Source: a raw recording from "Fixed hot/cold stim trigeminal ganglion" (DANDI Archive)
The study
Larval zebrafish were imaged by two-photon microscopy while flowing water was warmed and cooled in a fixed sequence, to study responses of trigeminal ganglion neurons (head somatosensory neurons); the archive also names the lateral hypothalamus.

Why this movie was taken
It is one of many recordings, with several planes per fish, each with its own run of the sequence. It was not chosen for its content and may be uneventful. Fish 81, 6 days old, nac -/-; Elavl3-H2B:GCaMP6s: neuronal nuclei brighten as calcium rises. The file name says 'vglut', possibly a second label. Single grey panel, one plane (index 2) aimed at the trigeminal ganglion; neighbouring brain and ganglia may be in view, and nothing is labelled. 0-1073 s, 198 frames, 5.4 s averaged in each, so brief events are blurred; 0.434 µm per pixel, field about 167 µm; orientation unknown. Fixed contrast; motion and bleaching uncorrected, and sideways or depth shifts can mimic activity. Water: about 24 °C at start, 18.9 at 80 s, 24.7 at 108 s, 29.9 at 168 s, 28.0 at 195 s, 32.8 at 225 s, about 32 to 309 s, 18 at 416-499 s, 24.5-25 at 547-629 s, 31.5 at 662-734 s, 24.3 at 868 s, 18-18.6 at 923-972 s, 27.8 at 1024 s, 24.9 at 1053 s, 29.9 at end.

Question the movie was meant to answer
Does fluorescence of neurons in this plane change with water temperature, and if so, where and when?

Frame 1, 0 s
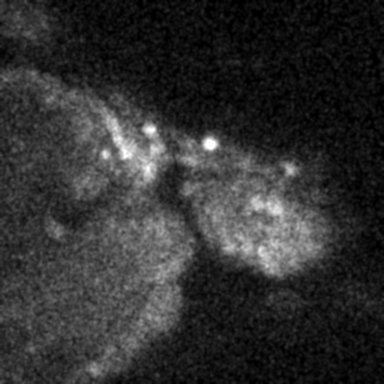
Trigeminal sensory neurons sample the temperature of the larva's skin: each sends one branch to free endings in the head epidermis and another into the hindbrain. In zebrafish and other vertebrates, TRP-family channels such as TRPA1 and TRPV1 help turn heat into depolarisation, while cold sensing in fish is less well understood. Spikes admit calcium, some reaches the nucleus, and nuclear GCaMP6s reports it with a lag and slow decay, so a neuron driven by warming or cooling should brighten over several frames.

The compact oval cluster, roughly 60 µm long and separated from the larger neural mass by a dark, unlabelled cleft, is probably the trigeminal ganglion; the larger mass is probably brain. Dense nuclei glow dimly and fairly evenly in both, as expected of neurons near resting calcium at about 24 °C. A few ganglion nuclei are brighter, and one nucleus-sized spot at the ganglion's outer margin is by far the brightest, with other bright cells along the adjacent brain edge. One frame cannot separate ongoing firing from high indicator expression, a second label or an unhealthy calcium-loaded cell. The coming cooling and warming will test this: thermosensitive cells should change with temperature, repeatably, while their neighbours stay steady.

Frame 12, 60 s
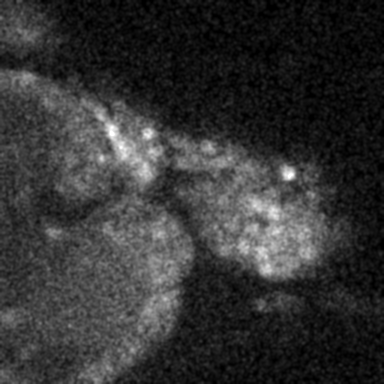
The brightest marginal nucleus probably loses calcium in place. It is brightest until about 25 s, then fades almost to its neighbours' level by 49 s as the water slips from about 24 to 22 °C, while the brain's outline and texture show a nearly constant depth from 22 s onward. Nuclear GCaMP6s decays in about 4 s (PMC8154985), so a fade lasting some 20 s suggests firing that winds down rather than indicator decay alone.

A second marginal nucleus, about 35 µm farther along the ganglion's outer edge, is bright by 11 s and stays bright to 60 s. Its rise coincides with a depth change in the first 20 s, when gaps open in the upper margin and landmarks shift by 1-2 µm, so a bright cell entering focus is as likely as firing. High expression or a second label also remains possible for this cell. Most ganglion nuclei show no clear coordinated rise. The cooling trough comes at 80 s, so cold sensitivity is only partly tested so far.

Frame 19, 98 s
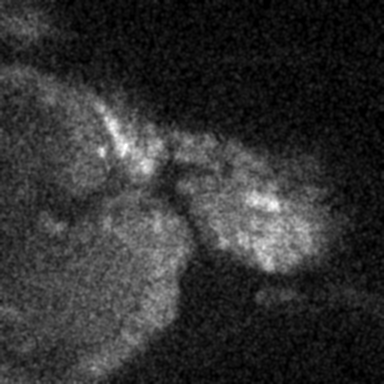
One neuron in the ganglion's upper margin is the first plausible cold-responsive cell. It rises to nearly twice its baseline at 71-76 s, as the water nears its 18.9 °C trough at 80 s, and is close to baseline by 93 s during rewarming. Small cells deep in the brain also appear at 82-87 s. Cooling-driven spikes would fit, because nuclear GCaMP6s decays in about 4 s (PMC8154985) and so follows firing on this time scale. A depth change between 76 and 87 s keeps this tentative.

Two neighbouring nuclei inside the ganglion strengthen by only about 15% from 60 to 87 s and stay there to 98 s, while the water rewarms. Cells moving into better focus could look the same, so they are weak cold candidates.

The marginal nucleus, bright to 76 s, is dimmer at 82 s and gone by 87 s, and a small brain spot that appeared at 65 s goes with it. Firing that stops as cooling ends would clear this fast, but so would leaving the plane; the simultaneous depth change prevents a choice. Most other ganglion neurons show no clear rise, so there is no ganglion-wide cold response.

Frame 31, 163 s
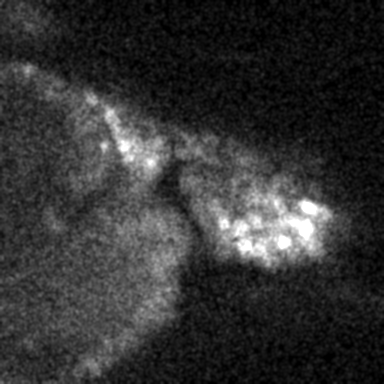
A large subset of ganglion neurons probably fires in response to warming, the strongest temperature response so far. The ganglion stays nearly steady from 98 to 153 s; then, by 163 s, as the water passes 29 °C, roughly eight or more nuclei in its outer and lower parts become very bright within one frame, raising that region's mean by about half. Warmth-driven depolarisation would make these cells spike and load their nuclei with calcium. Zebrafish TRPV1 opens above about 25 °C and knockdown embryos indicate a role in noxious heat sensing (PMC9309644), so it is a candidate channel. The late, sharp onset suggests a threshold, a rapid final rise, or a shared trigger such as a struggle.

Refocusing explains little of it. The faint tissue beneath the ganglion fades earlier, mainly between 131 and 153 s, and the brain keeps the same depth and moves by no more than about 0.5 µm as the nuclei light up. The upper ganglion stays dim and the deep brain does not brighten, arguing against a general signal change. Other larvae in this series brighten in the same part of the ganglion on the same ramp.

The cold-responsive reading of the paired nuclei remains weak: they stay bright to 153 s, long after rewarming began.

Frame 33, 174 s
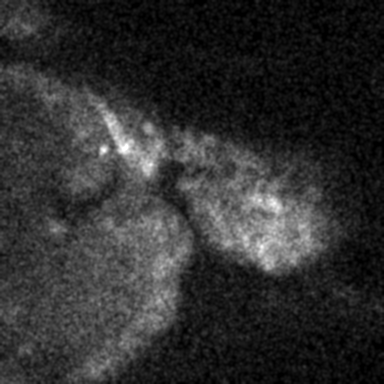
The bright ganglion nuclei do not sustain their signal through the warm peak, so these neurons fired a short shared burst rather than following temperature. Their mean rise halves by 169 s and they no longer stand out by 174 s, although the water peaks at 29.9 °C at about 168 s. Nuclear GCaMP6s decays in about 4 s (PMC8154985), so a fall of this speed is what a burst ending near 163 s should leave.

The same nuclei are still recognisable, but dimmer, at 169 s, and the brain's texture shows the same depth, which fits falling calcium better than cells leaving focus. Only by 174 s does a small depth change seem to begin, as a faint spot appears at the brain's edge. The paired central nuclei become distinct again once their bright neighbours fade.

What triggered the burst is open. Rapidly adapting heat-sensitive neurons would fit. So would a heat-provoked movement that excites touch-sensitive neurons; zebrafish trigeminal neurons are usually silent and fire one or a few spikes to touch (PMC4846379). The step toward 33 °C is the next test.

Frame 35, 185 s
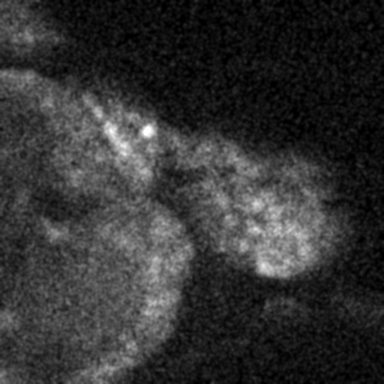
The tissue is probably still settling to a new depth, so the ganglion shows no clear calcium response to the slight cooling from 29.9 toward 28 °C. The paired central nuclei separate into two spots by 180 s; by 185 s one has blended into its neighbours and the other is dimmer, while several small nuclei toward the brain side become distinct. Falling calcium could explain the fading, but the ganglion's lower end also becomes rounder, faint tissue reappears beneath it and the cleft blurs, as expected if different cells are entering focus. The pair's fading during cooling gives no support to the earlier cold-responsive reading.

A nucleus-sized spot at the brain's edge beside the ganglion brightens sharply by 180 s and stays bright. Warmth-driven firing is possible, but a nearby bright spot deeper in the brain vanishes in the same step, so a persistently bright cell moving into the plane is more likely. Its behaviour as the water approaches 33 °C will help separate these.

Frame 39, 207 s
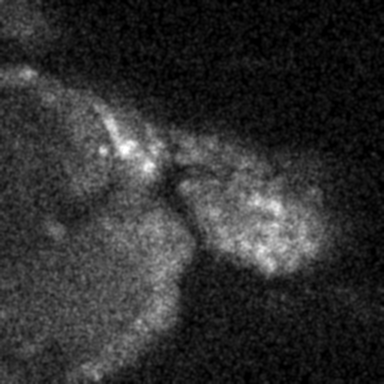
The ganglion shows no warmth-driven burst as the water cools to 28 °C and rewarms to about 30 °C by 207 s; its changes come from the plane returning to its earlier depth. The outer and lower neurons keep the same mean brightness from 180 to 207 s. Between 196 and 207 s the paired central nuclei become distinct again, the cleft sharpens, the ganglion's lower end narrows and the faint tissue beneath it nearly vanishes, restoring the view seen near 153 s. Neuronal firing would not rearrange anatomy this way.

The bright brain-edge nucleus weakens from 191 to 202 s and has no clear match at 207 s, so it gives no support to sustained warmth-driven firing and may simply have left the plane.

A different neuron, at the lower end of the brain's streak, is somewhat brighter at 207 s than it was at this depth at 153 s. Warmth-driven firing is possible, and the step to 33 °C will test it.

This step does not resemble the one at 163 s, when many ganglion nuclei lit up while the depth stayed constant. Water near 30 °C on a rising ramp therefore does not guarantee a burst.

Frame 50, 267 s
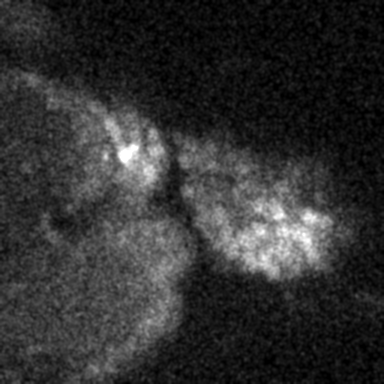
Heat recruits two kinds of response: repeated short bursts in the outer and lower ganglion neurons, and a sustained one in a brain neuron at the lower end of the streak. That brain neuron brightens from 207-212 s, as the water passes 30-31 °C, and stays bright to 267 s throughout the hold near 32 °C. It is the first cell here whose signal follows heat rather than a moment within it.

The ganglion neurons burst at 218 s (about 32 °C), 234 s and 267 s, each time dimming again within one or two frames although the water is nearly steady. A nucleus at the ganglion's outer edge stands out every time, suggesting that the same cells return. Such falls fit clearance of nuclear calcium after brief firing. The brain's depth is almost the same during and between bursts, so refocusing explains little. The brain does jolt by about 1 µm at 267 s, so movement and mechanosensory drive remain possible.

The paired central nuclei remain recognisable throughout, though blurred at 240 s. High expression or tonic firing would explain this better than a response to either cooling or warming.

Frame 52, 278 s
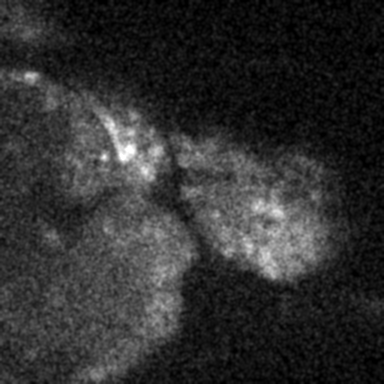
The outer and lower ganglion neurons lose their bright signal within one frame, by 272 s, and stay dim at 278 s, although the water remains near 32 °C. Heat alone therefore does not hold their calcium high. The drop resembles the one after 163 s and fits clearance after a short burst, since nuclear GCaMP6s decays in about 4 s (PMC8154985). The brain keeps almost the same depth from 267 to 278 s, so a different layer entering focus is unlikely to be the main cause.

The paired central nuclei survive the change, blurring at 272 s and separating again at 278 s, which fits steady brightness.

The brain neuron at the lower end of the streak stays bright while the ganglion dims, so its heat response is sustained and independent of the ganglion's bursts. The streak itself, about 25 µm long and visible since the start, is a separate feature. A histone-bound indicator should not fill a neurite, so it may be a row of flattened nuclei or a second label.

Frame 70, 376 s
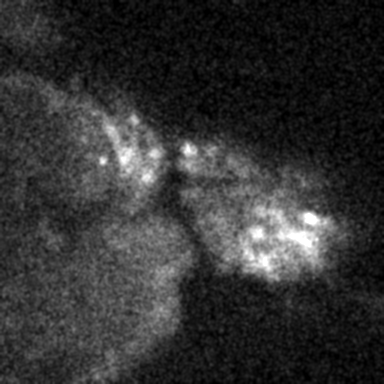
The outer and lower ganglion neurons keep firing in short shared bursts, and one burst falls outside the heat. They brighten at 283 s during the 32 °C hold, at 327 s (about 31 °C by interpolation), and most strongly at 376 s, when cooling has reached about 24 °C. Their bursts are therefore not specific to warming. Each lasts a frame or two and includes the outer-edge nucleus, which makes the ganglion's margin seem to extend. The brain's streak, neighbouring spots and depth are little changed, so calcium entry explains this better than refocusing; a movement could be the trigger.

The brain neuron at the lower end of the streak stays bright through the heat and declines only slowly during the cooling, to about 25 °C by 370 s.

A nucleus at the ganglion's upper end, beside the cleft, is a new cooling candidate: it is distinct at about 26 °C (365 s) and bright at 376 s. The hold at 18 °C and the later rewarming can test it. The paired central nuclei stay fairly steady to 359 s, through both heat and cooling, then become less distinct. A bright cell farther along the brain's edge fades between 310 and 343 s, probably through slow drift.

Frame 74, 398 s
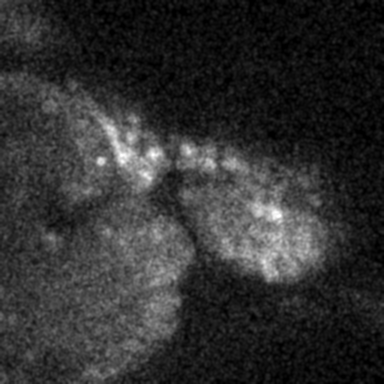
The outer and lower ganglion neurons lose their bright signal while cooling continues from about 24 to 21 °C (interpolated), so cold does not sustain it either. Most of the fall comes by 381 s and the rest by about 392 s. This looks like the decline at 163-174 s and fits nuclear calcium clearing after a short shared burst. A movement may have accompanied it: the brain sits about 1 µm out of place at 381 s and its streak smears, then sharpens again by 392 s. The ganglion neurons stay dim after the brain returns, so depth shift alone does not explain the fall.

The paired central nuclei separate again by 392-398 s, supporting steady brightness.

The upper-end neuron, the cold candidate, stays bright after a dip at 381 s, when the tissue was displaced, and two neighbours along that margin become distinct by 398 s. Growing cold-driven firing would fit, but so would slow refocusing; the 18 °C hold and the later rewarming remain the test.

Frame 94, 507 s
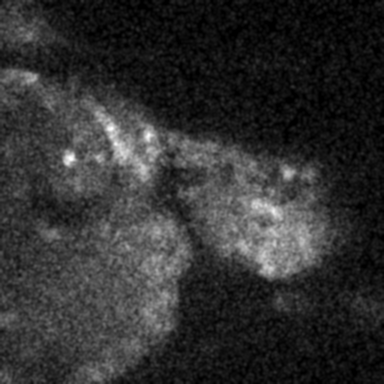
Several neurons now make a strong case for a cold response. Two nuclei in the ganglion's upper margin, faintly distinct at 398 s, become very bright by 403-414 s as the water falls from about 20 to 18.5 °C. One lies where the weaker rise occurred near the first cold trough. Two brain-edge neurons beside the streak brighten with them, small deep-brain cells appear at 425-441 s, and a nucleus at the ganglion's outer margin flares at 436-447 s. They brighten in place while the depth, cleft, streak and outline change little, so cooling-evoked calcium entry fits better than refocusing.

The responses do not last, although the water stays at 18 °C. One marginal neuron is dim by 441 s; the other and the brighter brain-edge cell hold to about 450 s, then fade toward baseline by about 485 s. With an indicator that decays in seconds, this implies firing that outlasts the fall in temperature and then adapts. Outer and lower ganglion neurons mostly stay dim.

The upper-end candidate from 376 s faded by 409 s, so it may respond early in cooling rather than to cold itself. From about 470 s gaps open in the upper margin and another outer nucleus and a brain-edge cell appear before rewarming, with a measurable depth drift, so these late changes are less certain. The next cooling, to 18 °C after 868 s, can test repeatability.

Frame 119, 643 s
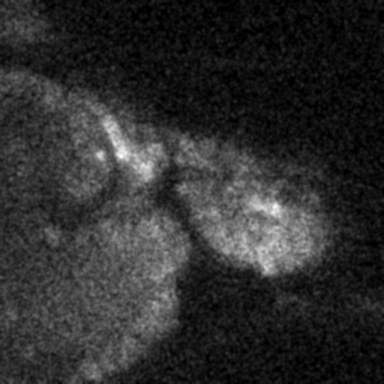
One neuron at the ganglion's outer margin probably fires during rewarming, but it is not a specific warmth detector. Already moderately bright at 507 s, it dims by 517-528 s, rises from 534 s and stays very bright to about 566 s, as the water reaches and holds near 24.5 °C, then fades through 577 and 599 s and is lost by 621 s. It lies where a marginal nucleus was bright from 11 to 76 s, while the water was cooling, and is probably the same cell. Its neighbours do not flare, so there is no ganglion-wide rewarming response.

Focus also drifts. The depth excursion is largest at about 534-577 s, when the streak weakens, and has reversed by 621 s, so the plane helps to reveal and then hide this cell. Yet at a similar depth near 190 s, at 28-29 °C, the same place was much dimmer. Calcium entry near 24 °C therefore probably adds to the refocusing.

The paired central nuclei persist throughout; one strengthens by 621 s, before the next heating, so heat did not start it. At 643 s, near 28 °C by interpolation, the outer and lower neurons remain dim.

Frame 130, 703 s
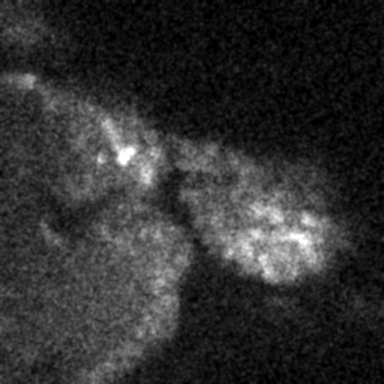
The outer and lower ganglion neurons probably fire in short shared bursts during heat rather than encoding its level. Dim at 654 s, they brighten together at 664 s, just as the water reaches about 31.5 °C. They are dim again by 675 s and brighten once more by 703 s, although the heat is held. Much the same outer nucleus and inner band return both times, while the cleft, the upper ganglion and the brain's depth change little. The fall takes up to 11 s, long enough for nuclear GCaMP6s to decay, so calcium entry is the best reading. The trigger may still be a struggle that excites mechanosensory neurons.

The brain neuron at the streak's lower end repeats its heat response. It flashes at 664 s, dips, then rebuilds from 681 s to a strong level by 692-703 s. It was also bright throughout the first hold near 32 °C and near baseline in cold. It lies about 9 µm from the brain-edge neuron that was bright at 414-436 s, so these are different cells with opposite temperature preferences. The paired central nuclei remain fairly steady.

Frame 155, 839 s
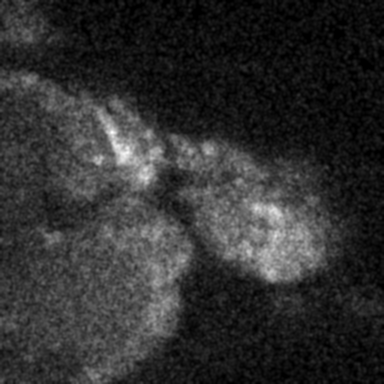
The outer and lower ganglion neurons fall quiet only as the heat is withdrawn. They burst again at 719 s, near the end of the 31.5 °C hold, and more weakly at 757 s, when the water has just begun to cool and is still about 30 °C. No further burst appears through slow cooling to about 25 °C by 839 s. This supports transient bursts that cluster in heat over a sustained heat code. The paired central nuclei remain bright throughout, fitting tonic firing or high expression.

The brain neuron at the streak's lower end declines more slowly: it stays bright to about 800 s, near 26.5 °C, and has largely merged with the streak by 839 s. The same slow decline followed the first heat hold, so falling firing as heat ends is the likeliest cause, although slight refocusing may contribute.

Near the cleft, several upper-margin nuclei become distinct by 773 s. The one at the ganglion's upper end, the early-cooling candidate of 365-398 s, is brightest at about 790-812 s, between 27.5 and 26 °C, and fades while the depth stays the same. Its second modest rise early in a cooling ramp favours a real response. A different nucleus along this margin stands out at 839 s. The coming drop to 18 °C will test them.

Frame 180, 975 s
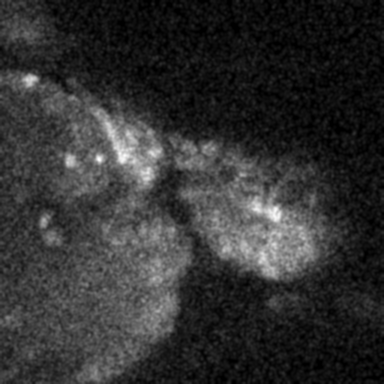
Cooling again recruits neurons in sequence, the best sign of repeatability so far. One ganglion nucleus near the cleft, rising from 844 s at about 25 °C, blazes to 888 s and falls back by 904 s. A second, farther along the upper margin, rises from 861 s, peaks at 882 s and is weak by 904 s. Both occupy the places of the two marginal nuclei that were bright in the first minute or so, as the water first began to cool, so they are probably the same cells. The depth shifts slightly as they appear, but holds while they peak, so calcium entry is likely and refocusing may help.

The upper-margin neurons of 403-450 s lie only a few micrometres away but do not flare this time; the plane was at a different depth then, which may explain the change of cells.

The cold itself recruits brain neurons. The nucleus beside the streak that was bright at 414-436 s brightens in the same place at 926 s, peaks at 942 s and dims by 975 s. Deep-brain cells appear at 926-959 s, as they did near the two earlier troughs. A response confined to cold that then adapts fits better than chance refocusing, although some of these cells also change position with the plane.

Outer and lower ganglion neurons stay mostly quiet; one central nucleus strengthens late.

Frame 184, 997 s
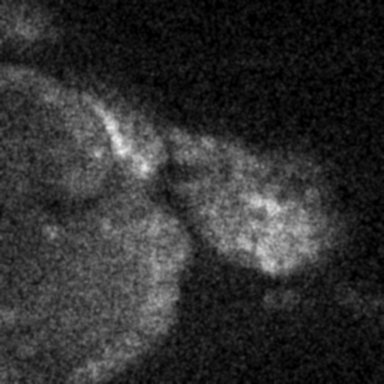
Rewarming from about 18 to 25 °C (interpolated) evokes no clear burst in the ganglion; instead, several bright cells fade. The paired central nuclei, one of which had strengthened during the cold, dim and blur from 986 s but remain recognisable at 997 s. The nuclei between the streak and the cleft also weaken gradually, while the streak itself stays bright. Waning cold-driven firing would fit both declines.

A depth shift probably contributes, however. The bright spot on the upper brain edge is gone by 980 s, the deeper spots fade at different times up to 991-997 s, and the ganglion's lower end moves by about 2-3 µm as faint cells beneath it become more distinct. For the brain neuron beside the streak, whose fading began before rewarming, adaptation to cold remains the better reading.

The outer and lower ganglion neurons show no shared flare. Their earlier bursts came mostly in warmer water, and the outer-margin rewarming candidate flared near 24.5 °C, so the coming seconds are its real test.

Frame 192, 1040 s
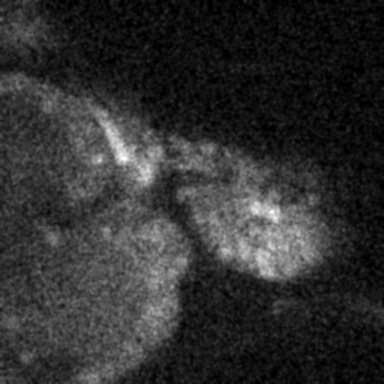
Warming to 27.8 °C recruits no visible burst among the ganglion neurons. No nucleus at the outer margin flares as the water passes 24.5 °C, and the outer and lower neurons stay at a similar moderate level through the 1024 s peak and the cooling that follows. This is not a fair test of the outer-margin candidate, because the plane does not reach the depth at which that nucleus was visible before. This peak is also cooler than the 29-32 °C at which most shared bursts occurred, and the brain neuron at the streak's lower end, bright near 32 °C, stays at its baseline. That fits a threshold above about 28 °C for both.

The paired central nuclei become crisper and somewhat brighter by 1035 s, at about 26.7 °C (interpolated), and stay so at 1040 s. Slightly more firing is possible, but refocusing is likelier: brain and ganglion have shifted together by about 3 µm, faint cells below the ganglion fade, and the gap beneath its upper margin sharpens. That they recover in warmth weakens my suggestion at 997 s that waning cold-driven firing dimmed them.

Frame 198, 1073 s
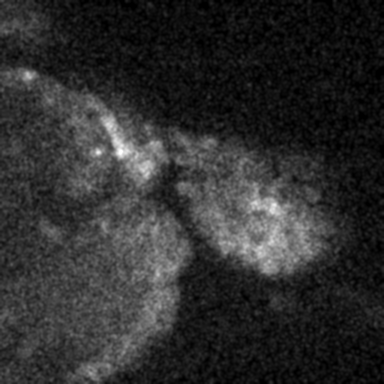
The outer and lower ganglion neurons fire no visible shared burst as the water dips to 24.9 °C and rewarms to 29.9 °C, and the brain neuron at the streak's lower end does not clearly brighten. Their nuclei stay at baseline to 1073 s. The water passes 29 °C only in the last few seconds, so this barely tests the heat response and a delayed burst would be missed.

The paired central nuclei persist but soften slightly by 1068-1073 s. Less firing is possible, but refocusing is likelier: brain and ganglion shift by about 2 µm after 1057 s, faint cells below the ganglion fade, and a spot appears on the brain's edge at 1073 s, most likely another bright cell entering focus.

Over the recording, upper-margin ganglion neurons and brain-edge neurons brighten transiently in cooling or cold, some at the same place twice. One brain neuron stays bright through both holds above 31 °C. The outer and lower ganglion neurons burst mostly in warm water, but intermittently, and movement may have triggered them.

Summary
Trigeminal neurons carry temperature and touch from the head skin to the hindbrain. Firing loads their nuclei with calcium, which nuclear GCaMP6s reports with a decay of about 4 s (PMC8154985). Three patterns appear here. Outer and lower ganglion neurons fired together in short bursts at 163, 218, 234, 267, 283, 327, 376, 664, 703, 719 and 757 s, each gone within about 5-15 s. Ten of these eleven began at 29 °C or above, although the water was that warm for only about a quarter of the recording; the one at 376 s came at 24 °C during cooling. Upper-margin ganglion neurons and brain-edge neurons brightened during cooling or near the cold troughs, then faded during the hold. One brain neuron beside the cleft stayed bright through both heat holds. Two central nuclei stayed recognisable almost throughout, fitting tonic firing or high expression. Depth also shifted, most at 180-200 and 534-577 s, and probably revealed or hid some marginal cells.

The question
Yes, for some neurons. During cooling to 18 °C, two upper-margin ganglion neurons and brain-edge neurons brightened from 403-414 s at constant depth; one of them had risen weakly near the 80 s trough. In the last cooling, upper-margin cells brightened at 844-893 s from about 25 °C, in the places of nuclei bright in the first minute. A brain-edge neuron beside the streak repeated in the same place at 403-470 and 926-970 s, and deep-brain cells appeared near all three troughs. For heat, the neuron at the streak's lower end was bright from about 210 to 360 s and from 681 to 800 s, at baseline in cold and little changed at 27.8 °C. The ganglion's outer and lower bursts clustered in heat but did not encode its level. In four other larvae of this series, the same part of the ganglion brightened on the first warming and upper-margin cells brightened in the main cooling. Mean deep-brain signal rose by about 0.8% per °C of cooling, so small graded changes should not be read as firing.

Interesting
1. Outer and lower neurons burst as a group, mostly in heat, with the brain's depth nearly constant. They may share noxious heat input, with TRPV1 a candidate (PMC9309644), or mechanical drive from heat-provoked struggles. Confidence is high that calcium rises, low for its trigger. Tail tracking and paralysis would separate these.

2. Cooling recruits different cells at different moments: one at the ganglion's upper end near 26 °C, others near 25 to 22 °C, and others near 20 to 18 °C. They could have different thresholds, or respond to falling temperature and adapt. Confidence is moderate for the responses, low for the ordering, because the plane's depth differed between coolings. Repeated cooling at several rates, with volumetric imaging, would test this.

3. A heat-sustained neuron and a cold-activated neuron lie about 9 µm apart beside a streak about 25 µm long in the brain, visible throughout. They may be second-order thermosensory cells; that is a guess. Histone-bound GCaMP should not fill a neurite, so the streak may be a row of flattened nuclei or a second, possibly vglut-driven, label. Confidence is high in its presence, low in its identity. Two-colour stacks and siblings lacking any second label would resolve it.

